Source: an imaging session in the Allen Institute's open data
# A quiet visual neuron whose lower and upper dendrites receive different messages

Just beneath the surface of a mouse's primary visual cortex sits a neuron that is told a great deal and says very little. The glutamate arriving on its dendrites identified which of eight moving patterns was on the screen in 93% of trials. Its cell body produced only 46 clear calcium events in about 19 minutes, and these showed no reliable preference for any pattern.

Two things stand out in this cell. Its inputs change with depth. Branches level with or below the cell body receive input concentrated on a limited range of orientations. Branches a few tens of micrometres higher receive a broader mixture, and only their tuned input grows when the mouse runs. And its rare output coincides with brief surges of glutamate across the whole sampled tree, which are commoner during a stimulus but also occur without one.

## The cell and the experiment

An excitatory neuron in layer 2/3 collects thousands of synapses from its neighbours, from layer 4, from the thalamus and from other cortical areas. Many of the sending cells prefer edges of one orientation. Earlier work found that differently tuned inputs are intermingled on the dendrites of a single neuron (Jia and colleagues, 2010), although similarly responding cells are preferentially connected (MICrONS wiring study, PMC10054929). How one output emerges from this mixture is best studied by watching both at once.

This neuron carried a green glutamate sensor, iGluSnFR4s, which brightens where transmitter is released onto it (Nature Methods, 2025, PMC12904790). It also carried a red calcium sensor, RCaMP3, which reports firing indirectly. Its cell body lay about 100 µm deep, at the top of layer 2/3, and it is presumably a pyramidal cell. A two-beam microscope followed the cell body and 390 glutamate sites, about 50 times a second. The sites lay on 37 short dendritic segments between 62 and 126 µm deep.

Sites were found by their activity, so quiet synapses are missed. A site is also not always a separate synapse, since close neighbours share light. Keeping only sites about 3 µm or more apart leaves 171, and the main tuning results hold for these too. Signal sizes below are percentage changes in brightness, which do not translate directly into synaptic current.

The mouse, a four-month-old male, was awake and head-fixed on a running disc and had no task. It saw full-field gratings drifting in eight directions, plus blank trials, 40 times each. Each lasted two seconds, with about a second of grey in between. Opposite directions share one stripe orientation, called an axis here. All measurements come from this one neuron in one session.

## Individual inputs are sharp, but their average is faint

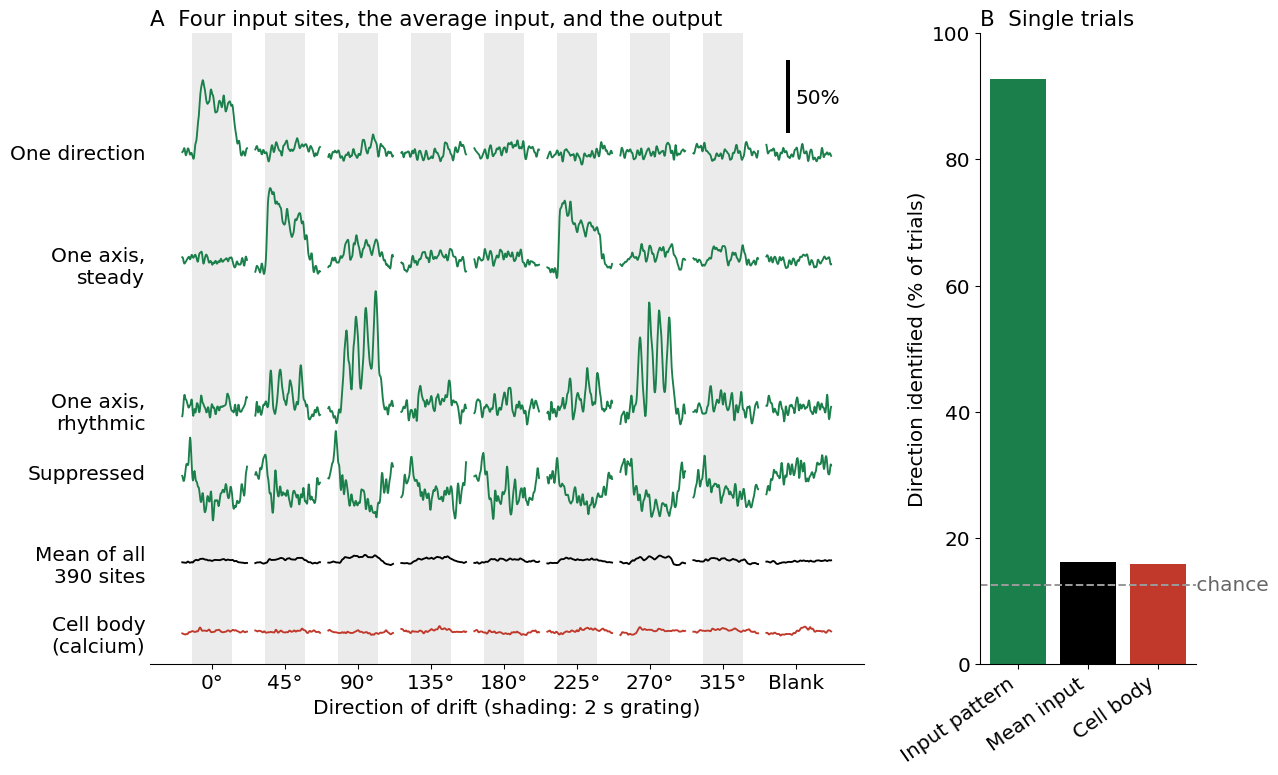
Two thirds of the sites, 260 of 390, distinguished between directions. Their tuning was stable, with a median correlation of 0.76 between the two halves of the session. At 65 strongly tuned sites, direction explained more than a fifth of the variation between trials. These rose by 18% for their preferred direction, 12% for the opposite one and only 1% for gratings at right angles, measured on trials not used to choose the preference. Fifteen of them favoured one direction over its opposite by more than threefold.

The strong sites reached half their peak about 0.12 seconds after a grating appeared. Some then stayed high, while others pulsed as each stripe passed. In all, 139 sites followed the grating's rhythm of two cycles a second. The neuron therefore probably listens both to simple-like cells, which care where a stripe is, and to complex-like cells, which do not.

Each grating recruited its own small group. The most responsive tenth of sites supplied 55% of the net response to a given direction. The average across all sites rose by just 2.0% above blank, ranging from 1.3% to 3.3% between directions, or by 2.7% when measured against a slower baseline. That average identified the direction on 16% of trials, close to the chance level of 12.5%. A typical strong site alone managed 21%, so the 93% depends on reading many sites together. A change of grating mostly changes which synapses are active, and alters the total rather little.

## A few inputs are most active when there is nothing to see

Taking all directions together, gratings raised glutamate at 120 sites and lowered it at 18. The suppressed sites lay at 11 places on different segments. Their median drop was 5%, the deepest approached 20%, and 16 of the 18 fell below blank for all eight directions. The clearest, like the one in the figure above, stayed low throughout the grating and took one to two seconds to recover.

Suppression persisted when the mouse was still. Sites picked out in half of the trials were also below blank in the other half in 20 of 23 cases. At three of the 11 places, adjacent sites cancelled the dip, so those could reflect imperfect separation of neighbours.

The sensor reports glutamate, so these dips are a withdrawal of excitation. The likely senders are cells that fire steadily on a uniform screen and are silenced by contrast. Such cells are known in the mouse retina, thalamus and cortex, but their location here is unknown.

## The lower branches agree on an orientation

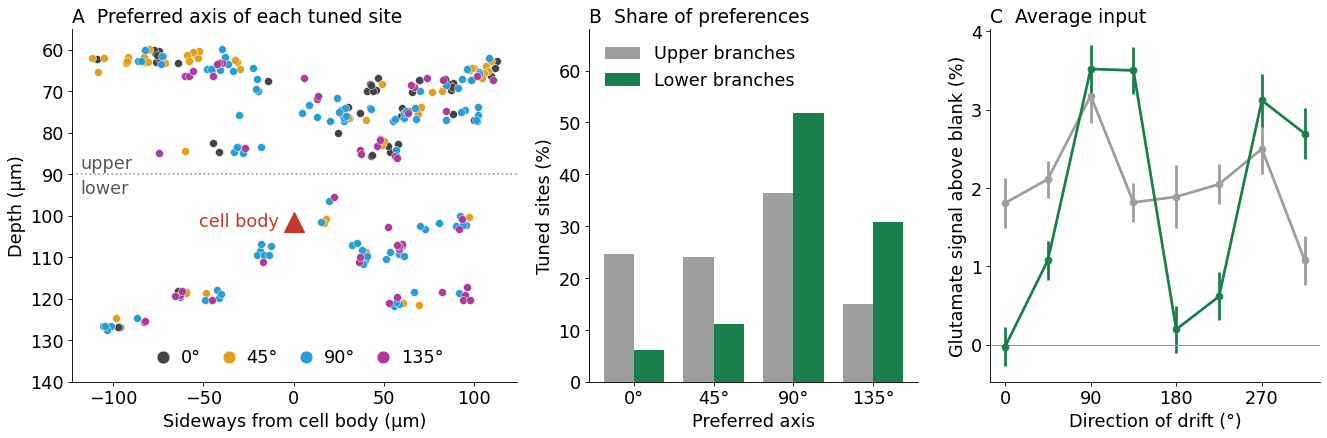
The lower branches, 97 to 126 µm deep, carried 116 sites on 14 segments. Of their 81 tuned sites, 83% preferred the 90° or 135° axis. On the upper branches, 62 to 85 µm deep, those two axes claimed 51% of 179 tuned sites. All four axes were well represented there, although 90° was again the commonest, at 36%.

The average input differed accordingly. On the lower branches it rose by 3.3% and 3.1% for the 90° and 135° axes, by 0.9% for 45°, and by only 0.1% for 0°. Every one of the 14 lower segments had its overall preference between 80° and 142°, on both sides of the cell body. The upper branches received between 1.5% and 2.8% for every axis, with a mild peak at 90°.

The upper inputs were not simply noisier. They were tuned about as often, 65% against 70%, and on their own they identified the direction in 90% of trials. They were individually selective but disagreed with one another.

Reassigning whole segments at random between the two groups produced so large a difference less than 1% of the time. The lower branches favoured nearly the same axis in the first and second halves of the session, 104° and 111°, and through the two microscope beams, 105° and 108°. The difference remained when the mouse was still and among well-separated sites, where the shares were 88% and 54%. Both groups lay at similar sideways distances from the cell body.

The change is gradual, and the boundary at 90 µm was chosen after seeing the data. The share of tuned sites preferring 90° or 135° climbed from 42% on the highest branches, less than 70 µm deep, to 65% between 70 and 90 µm and 83% below that.

A plausible explanation is that branches at different depths sample different axons. The lower ones are probably basal dendrites, within reach of axons from layer 4 and local layer 2/3 partners, whose connections favour similar tuning. The upper ones lie at the depth of layer 1, where axons from distant areas and the thalamus run. This would fit the finding that removing the apical tuft leaves the orientation tuning of layer 2/3 neurons unchanged, although removing two basal dendrites also shifted it only slightly (Nature Communications, 2019, PMC6879601). It remains a guess, because neither the branches nor the axons were traced.

## Neighbouring inputs share little beyond a few micrometres

The order seen across the tree was not built from obvious local clusters. Tuned sites within 3 µm of each other had similar tuning, with a correlation of 0.41. This fell to 0.17 at 3 to 5 µm and to 0.08 at 5 to 10 µm. The last value is indistinguishable from the 0.06 expected for random sites at a similar depth. Pooling all more distant pairs on the same segment left only a slight excess.

The resemblance at the shortest range could be real clustering, but one synapse seen as two sites would produce it too. The closest pairs tended to trade signal from moment to moment, which points to such splitting. The safer conclusion is that a large part of the tree can be biased towards one orientation while inputs a few micrometres apart are nearly independent draws from the available axons.

## The cell body is rarely active and shows no clear preference

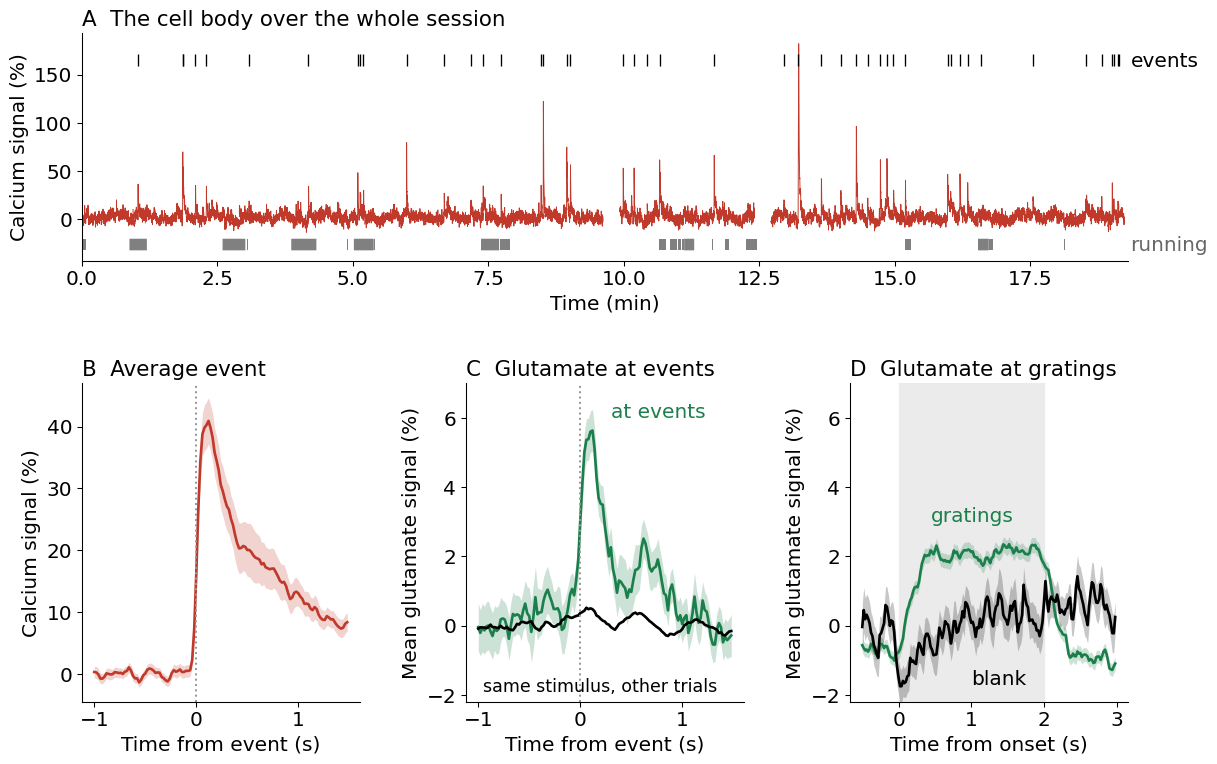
The cell body produced 2.5 clear calcium events a minute, with a median size of 37%. Only 33 of 311 usable grating presentations contained one. The rate was 3.1 events a minute during gratings and 1.6 otherwise (p = 0.02), but the excess lay in the small events. The larger half came at 1.3 and 1.1 a minute, and the largest of all came during a blank trial.

The timing of the events did carry a trace of the stimulus. About three quarters of those during gratings fell in the same half of the half-second stripe cycle (p of about 0.01). The rhythmic inputs probably help to set when the cell fires.

The lower branches predict a neuron that prefers the 90° and 135° axes. Those axes drew 19 of the 33 events, or 58%. That is no reliable excess over half, but neither is it reliably below the 68% expected if the extra events during gratings followed the lower branches. The 90° direction delivered the most glutamate of any stimulus and drew a single event, while its opposite drew five. Calcium in the cell body identified the direction on only 16% of trials.

So few events cannot show whether the cell inherits the bias of its lower branches. Single spikes may also have gone unseen, especially as green light leaks into the red signal. What is clear is that no grating drove it strongly. Perhaps these gratings, all of one stripe width and speed, were the wrong stimulus for this cell. Full-field patterns are also known to recruit strong inhibition, which neither sensor reports and which could cancel a small rise in excitation.

## Output coincides with a surge across the tree

The clearest companion of output was a brief, widespread rise in glutamate. In the first 0.2 seconds of 43 well-separated calcium events, the average site stood 4.7% above its usual level. At the same moments in other trials of the same stimulus it stood 0.5% above. The surge lasted about a quarter of a second and was roughly twice the size of the average grating response.

Glutamate was raised in 39 of the 43 events and, on average, on 36 of the 37 segments. The surge also appeared, at 3.7%, in the 11 events that fell outside gratings. During gratings, sites driven by the current stimulus gained no more than undriven ones, 3.7% against 4.5%. The surge was thus a general addition, with no sign that it amplified the visual message.

The simplest reading is that many presynaptic cells briefly fire together and push the neuron over threshold. Two observations limit that reading. First, glutamate led calcium by only about 10 milliseconds, less than one sample, so the order of cause and effect is unresolved. Red light leaking into the green signal could explain at most about a third of the surge, and the image showed no accompanying jolt. Some other effect of the cell's own firing on the sensor cannot be excluded.

Second, a surge was usually not enough. Surges at least as large as the typical one at an event occurred roughly 230 to 300 times, depending on how they are counted, and only about 20 came with a clear event. That is more than three times the chance rate, but over nine in ten passed without one. Inhibition that rises along with excitation, or the many synapses outside the sampled segments, may decide which surges succeed.

## Shared fluctuations continue without a stimulus

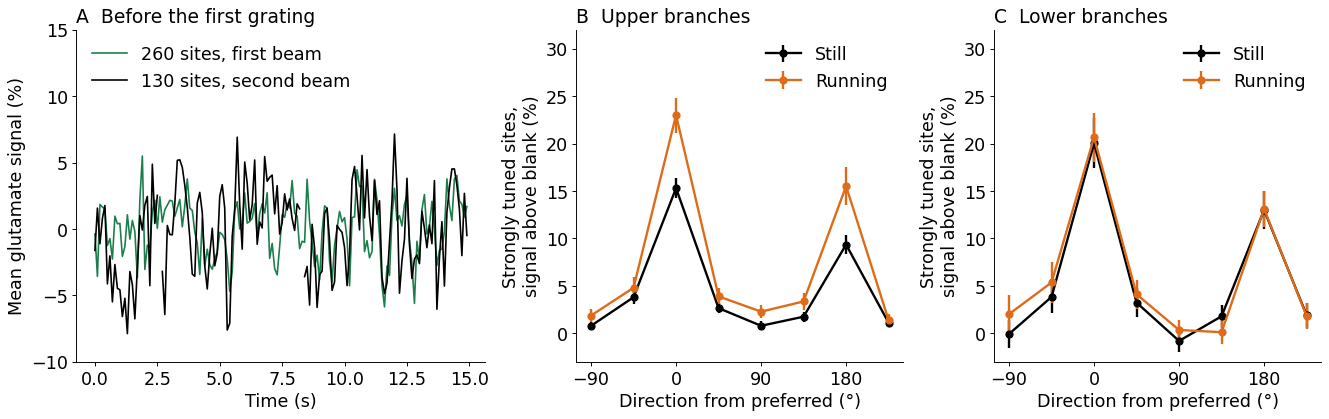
The surges appear to be the peaks of an ongoing fluctuation. With the mouse still and the screen grey, the separate sets of sites seen by the two beams rose and fell together, with a correlation of 0.54. The shared part had a standard deviation of 2.5% and lost half its memory in about 0.2 seconds. During gratings it was 2.7%, so vision did not quieten it. From one tenth of a second to the next, this background moved the total input about as much as a grating did. Gratings lifted the level on which it rode, and held 84% of the large surges in 55% of the time.

Any two sites on different segments were almost independent, with a correlation of about 0.01, a figure lowered by measurement noise. But 99% of sites leaned the same way as the population. Averaging hundreds of inputs cancels their private variation and their differing preferences, and preserves what they share. This is how so weak a correlation can dominate the summed signal.

Measured brain movement did not explain the fluctuation, and on the dendrites its colour matched the glutamate sensor better than a general change in brightness. However, the green signal on the cell body, which barely responded to gratings, followed it at more than half strength. Part of it may therefore be diffuse glutamate or a remaining optical effect.

Similarly tuned inputs also formed loose groups. During gratings, strongly tuned sites on different segments varied together from trial to trial more when they shared an axis than when they preferred perpendicular ones, with correlations of about 0.07 and 0.03. This is expected if the senders are connected to each other or share a source, although unrecorded changes in arousal or gaze could contribute.

On the grey screen the difference was small, and it disappeared among well-separated sites. An apparent grouping across whole blank trials was explained by carry-over from adjacent gratings. Spontaneous and evoked activity clearly share the tree-wide fluctuation, but the session gives little evidence that spontaneous activity replays orientation patterns.

## Running strengthens tuned input on the upper branches only

The mouse walked or ran for 18% of the session. At the strongly tuned sites, the difference between preferred and perpendicular gratings was then about 1.3 times its size at rest. Chance pairings of running with trials gave ratios between 0.87 and 1.15. Tuning kept its shape, with a median correlation of 0.90 between the two states.

The whole gain came from the upper branches, as the figure above shows. There the ratio was 1.44, against 0.95 on the lower branches, a gap that random reassignment of segments produced less than 1% of the time. The gap appeared both early and late in the session, so the gradual dimming of the sensor does not explain it. It also held among more weakly tuned sites, and among sites that all preferred the 90° or 135° axis.

Running also moves the brain, but a simple shift in brightness would not favour each site's own preferred grating. Locomotion is known to enlarge the visual responses of cortical pyramidal cells (Pakan and colleagues, 2016), so the senders to the upper branches most likely fired more, and the steadiness of the lower input is the surprise. It is a second hint that the two sets of branches listen to different cells. Running could not be separated from the arousal that accompanies it. The cell body showed no matching change, although its events were too few to reveal a small one: 10 of 46 fell during running, about the share expected from the time spent.

## What this neuron suggests

A neuron that would be classed as barely responsive from its cell body can be receiving a precise, stable and spatially organised account of the stimulus. In this cell the visual signal lay mainly in which synapses were active, while the moments of output coincided with much glutamate arriving at once. Its lower branches received a narrow message that running left alone, and its upper branches a broad one that running amplified. One guess is that the lower branches hold a latent orientation preference, which a better stimulus or weaker inhibition would bring out. If so, gently depolarising the cell should reveal a preference near 107°. Whether other superficial neurons divide their inputs by depth in this way is something one cell cannot show.

